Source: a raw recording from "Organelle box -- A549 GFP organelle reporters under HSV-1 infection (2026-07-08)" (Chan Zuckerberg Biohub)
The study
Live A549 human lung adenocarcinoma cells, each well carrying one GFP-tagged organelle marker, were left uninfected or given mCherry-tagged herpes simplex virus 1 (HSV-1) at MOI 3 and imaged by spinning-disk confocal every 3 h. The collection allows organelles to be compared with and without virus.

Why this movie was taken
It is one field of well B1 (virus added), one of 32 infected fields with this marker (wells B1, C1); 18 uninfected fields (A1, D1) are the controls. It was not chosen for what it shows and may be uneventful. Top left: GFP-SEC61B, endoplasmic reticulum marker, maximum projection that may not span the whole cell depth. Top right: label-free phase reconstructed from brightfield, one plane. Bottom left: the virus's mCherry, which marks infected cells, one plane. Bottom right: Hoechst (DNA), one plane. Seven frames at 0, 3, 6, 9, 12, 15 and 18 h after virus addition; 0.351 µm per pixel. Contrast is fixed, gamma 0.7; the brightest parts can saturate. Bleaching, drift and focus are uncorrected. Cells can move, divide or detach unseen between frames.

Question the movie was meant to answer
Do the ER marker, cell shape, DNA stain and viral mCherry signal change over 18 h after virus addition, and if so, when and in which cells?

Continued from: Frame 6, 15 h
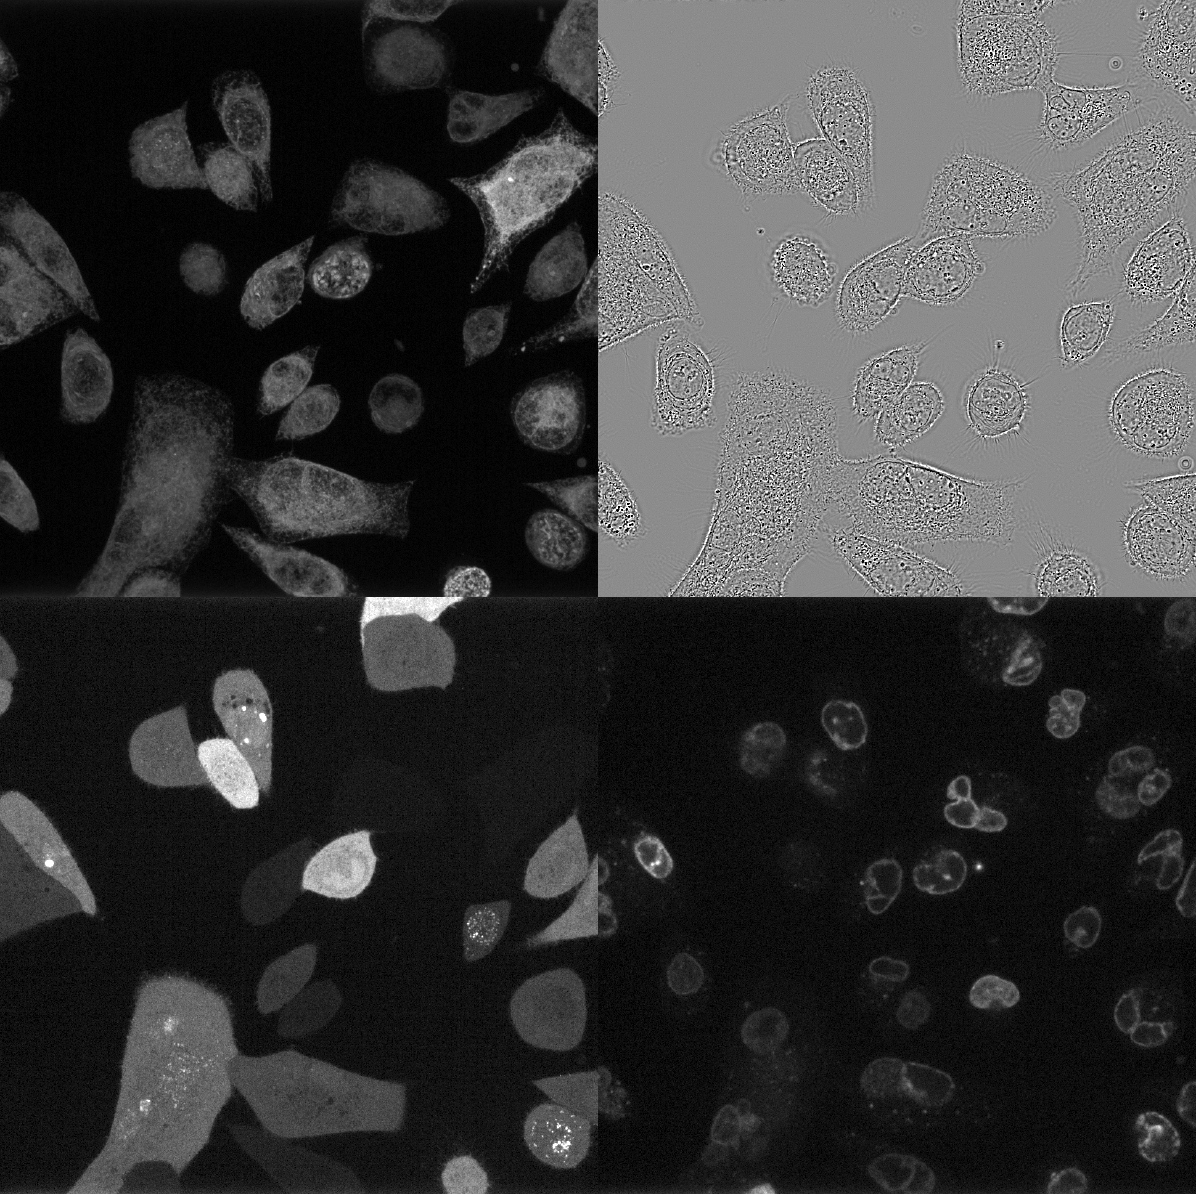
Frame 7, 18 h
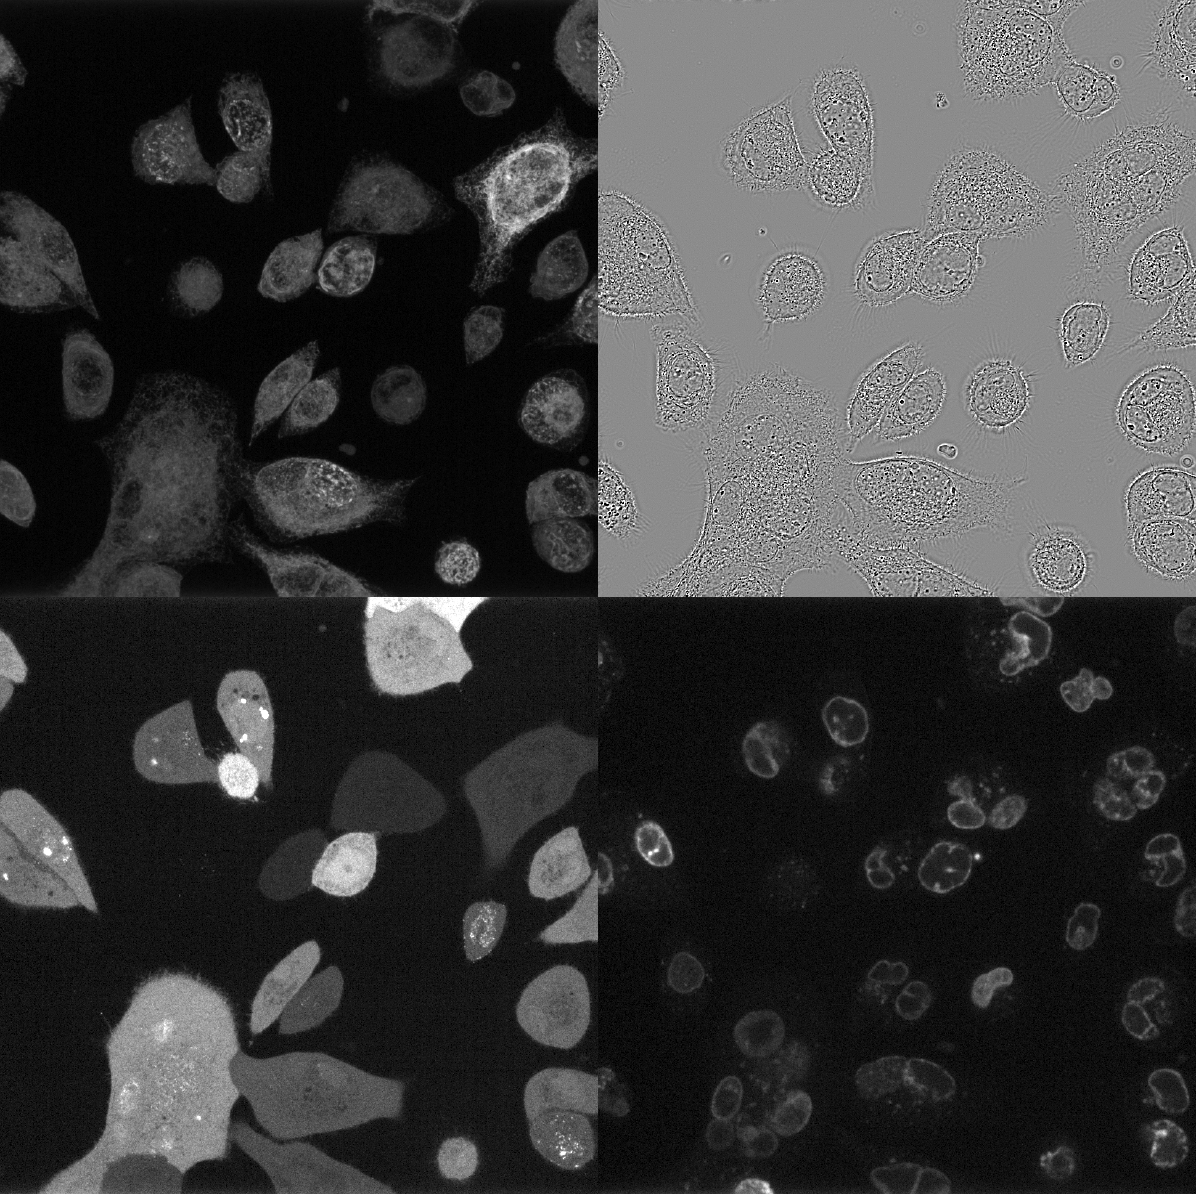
HSV-1 gene expression has reached still more A549 cells. mCherry is now clear in the three-nucleus cell and in the broad, multinucleate cell with the brightest SEC61B, and it has climbed steeply in the cell near the top, the elongated body and the small pair. The central cell has levelled off. Such late onset could be secondary infection or slow primary infection. A few compact or rounded cells remain negative.

At least five nuclei now show inside the elongated body, which carries even mCherry. This strengthens the case for a syncytium, while the sharp mCherry step at its neighbour's border suggests those two cytoplasms remain separate.

The brightest open-space cell has shrunk into a ball, leaving mCherry-filled strands that are probably retraction fibres, so cytopathic rounding continues. mCherry puncta have enlarged or appeared in the cells beside it and in the pair at the left edge.

SEC61B has newly condensed into coarse clumps over one of the diamond-shaped cell's two nuclei, the one with the chromatin rim; the other, with textured chromatin, is spared although both share a cytoplasm. ER clumping may therefore be tied to the state of the nearby nucleus. Clumps and bright strands have also formed around the nuclei of both cells beside the open-space ball, about 9 h after their reporter became clear. No interphase cell in three uninfected fields clearly shows this, so late, cell-specific ER remodelling goes with infection.

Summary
HSV-1 turns A549 nuclei into sites of viral replication and makes its envelope glycoproteins in the ER; DNA stain and SEC61B report on these two compartments. At 0-3 h the cells were spread, motile and still dividing, with reticular ER, textured chromatin and no mCherry. By 6 h many had retracted, mostly before detectable reporter, while four contracted cells were faintly positive. At 9 h mCherry was clear in a subset, and several nuclei had marginated chromatin, consistent with viral replication compartments. From 12 to 18 h mCherry rose and reached most cells, with onsets staggered by hours, probably through differing dose, pace or secondary infection. Strong chromatin rims went from about one nucleus in six at 12 h to over half at 15-18 h. SEC61B coarsened around nuclei in individual cells: the lower-edge spindle from 6-9 h, the central cell at 12-15 h, the diamond-shaped cell and two open-space cells at 18 h. Rounding continued, although some infected cells stayed broad, and an elongated body carrying several nuclei probably arose by fusion.

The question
All four readouts changed. Shape changed first, at 6 h, in both later-positive and persistently negative cells: ER-covered area fell from 58% of the field at 3 h to 32% at 18 h, while it rose to 78-88% in three uninfected fields. Retraction therefore goes with virus addition, but the movie cannot say whether reporter-negative cells were infected. Viral mCherry was marginal at 6 h, clear at 9 h and widespread at 15-18 h. DNA moved to nuclear rims in several positive cells from 9 h and in some dim cells by 15 h; strong rims stayed rare in uninfected fields. SEC61B clumped in some positive cells, most clearly at 12-18 h, and no interphase uninfected cell clearly matched it; other bright cells changed little. Uninfected fields also gained nuclei and showed mitoses, whereas nuclear number stayed flat here. Hoechst dimmed faster than in uninfected fields at 6 h, so bleaching alone is not the cause, but focus and chromatin change remain mixed. Two other infected fields, one from another well, showed the same order. Timing is known only to 3 h.

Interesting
1. Cells near the lower edge became one body with continuous ER, even mCherry and at least five nuclei by 18 h. One cell there was faintly mCherry-positive and its neighbour negative before the signal evened out. Virus-driven fusion is likely but unproven, since multinucleate cells existed at 0 h, also form without virus, and no merger was caught. Mixing two differently labelled populations, imaging every few minutes and blocking gB or gH would test it.

2. The three-nucleus cell had chromatin rims at 15 h while barely mCherry-positive, then brightened. Nuclear infection may precede visible reporter; I am moderately confident. Staining ICP4 and ICP8 in reporter-dim cells would test it. Adding a replication inhibitor would show whether rims need viral DNA synthesis.

3. In the diamond-shaped cell SEC61B clumped over the nucleus with a chromatin rim but not over its textured neighbour in the same cytoplasm. ER or nuclear-envelope remodelling may thus be local to a replicating nucleus; this is one cell, seen in projection. Z-stacks of binucleate cells with ICP8 and lamin staining would test it. mCherry puncta, which accumulated in some cells but not in the bright central one, also remain unidentified; LAMP1 and capsid co-staining would help.

